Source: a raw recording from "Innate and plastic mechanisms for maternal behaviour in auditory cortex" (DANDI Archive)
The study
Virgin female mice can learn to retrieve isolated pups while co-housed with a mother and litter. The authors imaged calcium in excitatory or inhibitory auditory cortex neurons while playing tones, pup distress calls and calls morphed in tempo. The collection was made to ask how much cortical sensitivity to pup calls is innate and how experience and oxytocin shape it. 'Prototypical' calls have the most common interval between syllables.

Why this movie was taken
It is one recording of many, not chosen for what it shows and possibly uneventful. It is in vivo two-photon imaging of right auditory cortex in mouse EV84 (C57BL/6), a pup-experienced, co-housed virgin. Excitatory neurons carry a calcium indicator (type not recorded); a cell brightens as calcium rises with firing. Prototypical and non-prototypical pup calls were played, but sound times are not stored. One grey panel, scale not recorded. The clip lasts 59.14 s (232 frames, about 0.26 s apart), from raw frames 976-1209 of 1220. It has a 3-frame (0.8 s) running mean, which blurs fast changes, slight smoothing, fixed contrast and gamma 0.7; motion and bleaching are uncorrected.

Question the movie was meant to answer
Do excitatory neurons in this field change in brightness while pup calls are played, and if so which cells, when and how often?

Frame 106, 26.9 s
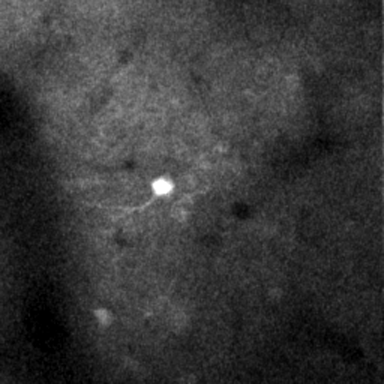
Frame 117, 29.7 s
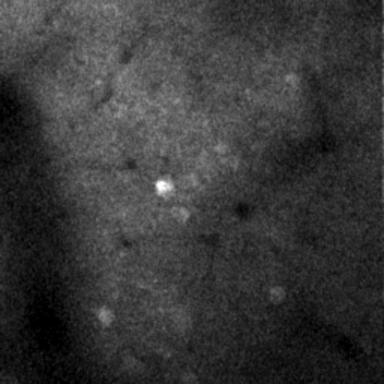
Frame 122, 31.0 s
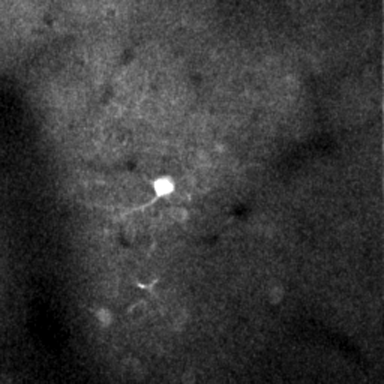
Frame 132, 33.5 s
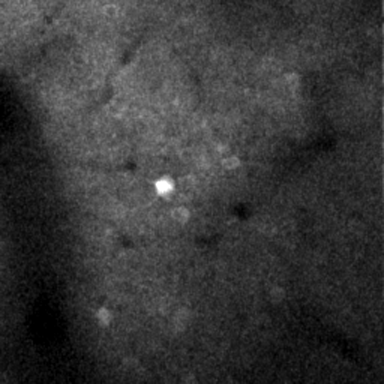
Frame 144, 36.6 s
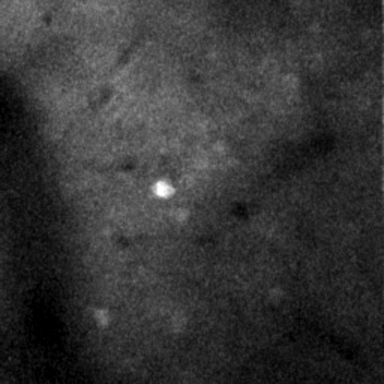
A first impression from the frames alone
The central patch probably holds two overlapping excitatory neurons that burst independently. Frames: at about 34.6 and 45.8 s the saturated patch is displaced toward its lower and lower-right edge, with processes running right, down and left. In the bursts near 10.8, 26.9, 31.0, 44.0 and 57 s the upper edge brightens and one curved lower-left dendrite lights. Both patterns repeat while nearby vessels look similar. Inference: two touching or overlapping somata with separate dendrites. The second burst about 3.6 s and 1.8 s after the first neuron, but only twice in five opportunities, so a fixed order is unproven. A single ROI would merge them into one falsely busy, falsely tuned cell.

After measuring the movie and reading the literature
One bright spot is probably two neurons
In one minute of recording, a bright spot in a mouse's auditory cortex that looks like one very active cell lit up in two different shapes with different branches, seven times one way and twice the other, so it is very probably two overlapping neurons.

No z-stack and no unclipped raw frames were available, so that this patch is two cells is an inference from shape and timing.

The brightest object at the centre of this field looks like one restless neuron. Of nine counted events in the minute, seven brighten the upper part of the patch and two (34.6 and 45.9 s) the lower part. The upper rim rises in 7 of 7 of the first kind and falls in both of the second; the lower rim jumps in 2 of 2 of the second and barely moves in the first. Branches switch too. A curved lower-left process exceeds all 117 non-event values in 6 of 7 upper events and neither lower one. A right-hand process does so in both lower events. Two branch results are weaker: the right process rises slightly at 44.0 s, and the downward process is clear in only one lower event.

Display clipping hides the patch centre, so I repeated the comparison on never-saturated pixels. Like events still match (0.32-0.83 and 0.81) and unlike events do not (-0.19 to -0.09). Without registration the split remains. The 0.8 s running mean blurs onsets but cannot move light sideways, and the lags of 1.8 and 3.7 s exceed it; no repeated frames were found. The excerpt limits us to two lower events.

Motion is not the cause: the field shifted 0.22 and 0.35 px at the switches, while 3.0-3.5 px would be needed and still fits poorly. Motion was larger, up to 1.45 px, at some upper events, and surround texture changed at 31.0 s, but those events share one footprint. Surround texture was flat at the lower events, which speaks against a focus change, though I had no known focus shift to prove the test sensitive.

The best explanation is two overlapping neurons, about 0.93 likely. One neuron with separate compartments is not formally excluded, but rim and branches change together. The footprints overlap, and NMF alone would not settle it.

No order is established: the lower cell follows 2 of 7 upper events, and random timing would do so about one time in five. The pair cannot be re-found in the same mouse's other movies, which show another field, and my automatic screen for other pairs failed on this known one.

This is a known kind of event. ABLE demixes cells that overlap because of poor depth resolution, and TUnCaT removes false transients from neighbours. Only the location of this pair is new. Whether one ROI merged them, or looked falsely tuned, is untested; the source paper could not be opened.

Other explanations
1) Lateral motion of one cell: against, 0.22 and 0.35 px at the B onsets where 3.0-3.5 px is needed, and the split survives without registration; about 0.01. 2) Axial motion exposing another plane: surround correlation is flat at B onsets (0.804 to 0.800, 0.779 to 0.778), but I had no known axial shift as a positive control, so this is weaker evidence; B's slow decay and A's continuing decay also argue against; about 0.02, and it would still imply two cells. 3) One neuron with separate compartments: soma rim and branches switch together, which is unlike a branch-only event, but no test here excludes it; about 0.03. 4) Clipping or processing artefact: against, same split on never-saturated pixels; about 0.01.

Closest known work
Nearest opened: PMC5661356 (ABLE). Same: low two-photon axial resolution makes cells appear to overlap, and such pairs are demixed in mouse cortex in vivo. Different: vibrissal cortex and a dedicated algorithm. Also opened: PMC8815790 (TUnCaT), which shows false transients from a neighbouring neuron or dendrite, recognised by a mismatched spatial profile. Abstracts only: PMC5871355 (CNMF-E), PMC10515957 (maskNMF). Not openable: PMC7677212. What is left as new is only the location of one such pair in this recording.

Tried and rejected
First registration script failed. Measurements with a wrong patch centre or a tight window are not relied on. NMF component gain was not specific. The automatic merged-cell screen missed the known pair. Its repeat-event correlations at other sites were mostly 0.5-0.97, but some were lower, down to -0.64, where visible neighbours, fine processes or weak events entered the window; I dropped it as a reference. Fixed A-then-B order not supported. My first report gave too low a motion limit and did not mention the motion at A events; corrected here.

